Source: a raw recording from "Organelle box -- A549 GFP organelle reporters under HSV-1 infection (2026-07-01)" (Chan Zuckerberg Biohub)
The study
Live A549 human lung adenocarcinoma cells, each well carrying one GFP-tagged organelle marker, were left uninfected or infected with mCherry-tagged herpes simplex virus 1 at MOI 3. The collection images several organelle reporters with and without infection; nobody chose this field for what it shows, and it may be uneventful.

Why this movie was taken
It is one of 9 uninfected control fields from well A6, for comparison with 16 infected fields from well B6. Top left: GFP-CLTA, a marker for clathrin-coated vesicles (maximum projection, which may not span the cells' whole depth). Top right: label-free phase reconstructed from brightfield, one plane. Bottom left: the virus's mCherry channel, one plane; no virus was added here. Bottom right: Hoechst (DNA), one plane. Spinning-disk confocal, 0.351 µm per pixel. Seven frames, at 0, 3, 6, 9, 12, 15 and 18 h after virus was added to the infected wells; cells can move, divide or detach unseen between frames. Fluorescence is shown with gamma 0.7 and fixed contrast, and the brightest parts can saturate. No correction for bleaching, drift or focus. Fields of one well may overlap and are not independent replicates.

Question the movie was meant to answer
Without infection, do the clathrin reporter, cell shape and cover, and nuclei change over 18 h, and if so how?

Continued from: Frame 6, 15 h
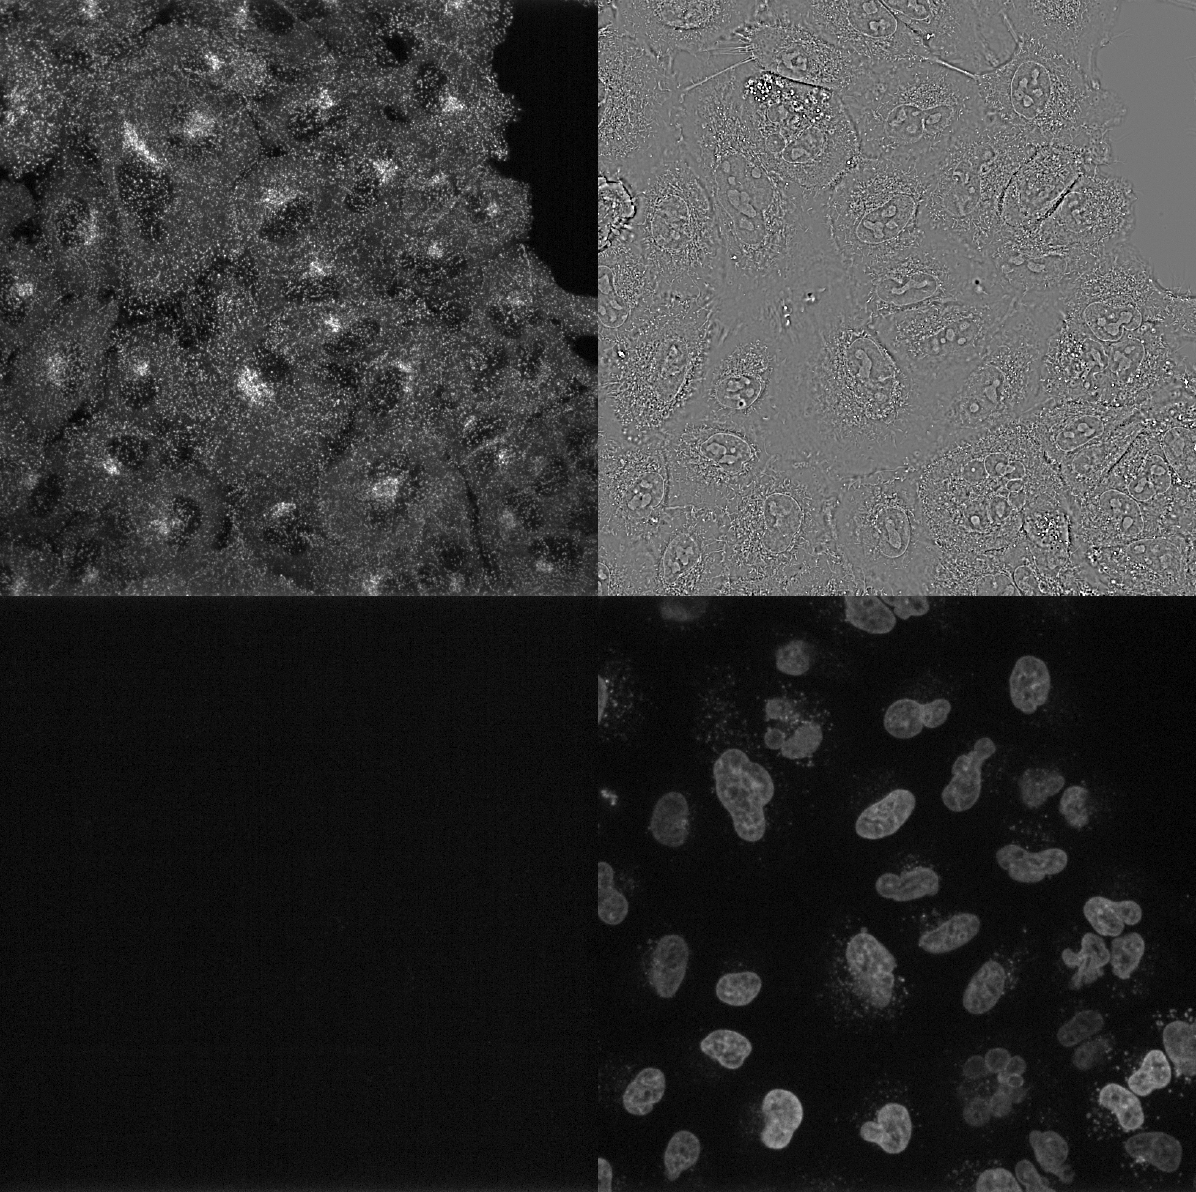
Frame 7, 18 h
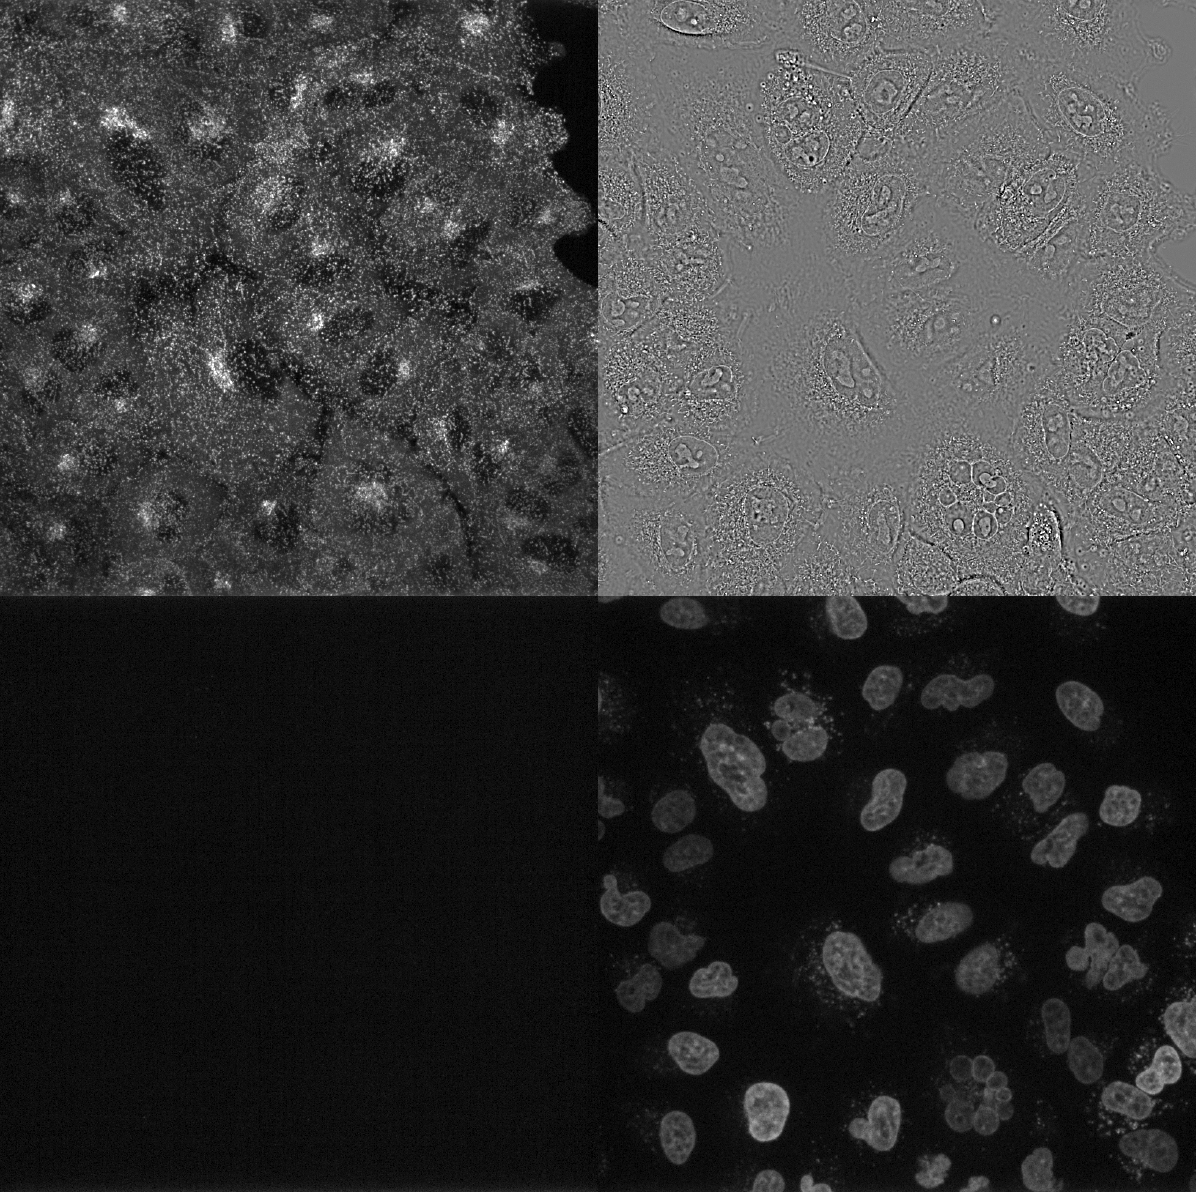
The uninfected sheet ends the movie still spreading and cycling, with its clathrin layout intact. Cells have pushed the free edge further into the empty area on ruffled margins, probably by lamellipodial protrusion, and now cover about 97% of the field, while narrow clefts inside the sheet shift as cells pull past one another.

On the side opposite the free edge, paired dim nuclei now lie where there were single nuclei in two places. In each pair the two nuclei are similar and together carry about the Hoechst of the single one, which favours divisions completed between frames over migration. At the lower border two small, bright, crumpled nuclei lie near where a large smooth one was, probably early-G1 daughters, although the border cuts them. No clear mitotic figure is visible. The granular rounded cell is gone from view; two flat nuclei with a dark boundary between them occupy its place, so it most likely divided.

Most interphase cells keep GFP-CLTA puncta and a juxtanuclear cluster; in the large central cell the cluster has lengthened beside its nucleus. The rosette's bodies are more sharply separated, partly perhaps through focus, and persist as a stable multinucleated or micronucleated state.

Across 18 h, then, division and crowding change the cells, with transient loss of the juxtanuclear cluster in mitosis but no lasting clathrin reorganisation. mCherry stays blank.

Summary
Uninfected A549 cells kept spreading, migrating and dividing while their clathrin system held the same layout. Interphase cells carried GFP-CLTA puncta out to their margins, probably endocytic and endosomal coats. Most also had a denser juxtanuclear cluster, probably coats on trans-Golgi and recycling membranes.

At 0 h the cells formed a patchy sheet with a wide free edge. One cell reached a probable metaphase at 6 h, its juxtanuclear cluster gone but dim, fine GFP-CLTA puncta still present. By 9 h at least five cells, including the largest and the metaphase cell, appeared to have divided, and their young daughters had crumpled or notched nuclei. Another metaphase and a probable anaphase or telophase followed at 12 h. By 15 h those cells had given flat daughters, each with its own cluster, so mitotic loss of the cluster was reversible. Divisions continued to 18 h.

Visible nuclei rose from about 30 to nearly 50 (edge-cut nuclei included, the rosette counted once), through division and perhaps immigration, and cover rose from 66% to 97% of the field. mCherry stayed blank.

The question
The movie answers the question largely. Cell cover increases at every step, and cells flatten into a crowded sheet after transient mitotic rounding (6, 12 and 15 h). Nuclei become more numerous, pass through condensed and crumpled states, and partly smooth again; many remain lobed. Their mean Hoechst signal falls by about 37%, while the summed signal changes little. That fits a limited amount of dye shared among more, flatter nuclei, though bleaching and focus may contribute. Interphase cells keep puncta and clusters at every time point, with the cluster missing in the two clear metaphase cells and present in daughters (9 and 15 h). Mean GFP-CLTA over cell-covered area dips by about 15% by 6 h and is nearly back at 18 h, and detected puncta stay at 13 to 14.5 per 100 µm². I see no lasting redistribution.

Two other uninfected fields also lose Hoechst brightness, gain cover (from 74 to 92% and from 55 to 96%) and end 8 to 10% lower in GFP-CLTA, so the dimming is not a sign of infection. In one infected field cover instead falls from 74 to about 54% as mCherry rises from 9 h. Single-coat dynamics and parentage remain hidden by 3 h gaps. The control fields share one well and may overlap, so they do not replace replicate wells.

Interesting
1. The rosette cell keeps about ten small nuclear bodies for 18 h without dividing, ringed around one GFP-CLTA cluster. It may have slipped out of a failed mitosis and kept a single microtubule-organising region. Persistence is clear; the cause is a guess. Lamin and gamma-tubulin staining, 3D imaging and EdU would test envelope, centrosomes and cycling.

2. The largest cell's clathrin ribbon becomes a compact cluster in each daughter by 9 h. By 15 h one of those daughters has a ribbon again, and by 18 h the other's cluster has lengthened. Ribbon length may follow cell size or cycle stage, or simply nuclear elongation. My confidence is moderate for the change, low for the cause. FUCCI with a trans-Golgi marker and frequent imaging would separate these.

3. A granule-rich cell near the free edge keeps several nuclear bodies and visibly fails to divide, while its granules gather to one side by 12 to 15 h. It could be stressed, or storing lipid or lamellar bodies. Confidence is low; BODIPY, LysoTracker and a senescence assay would help.

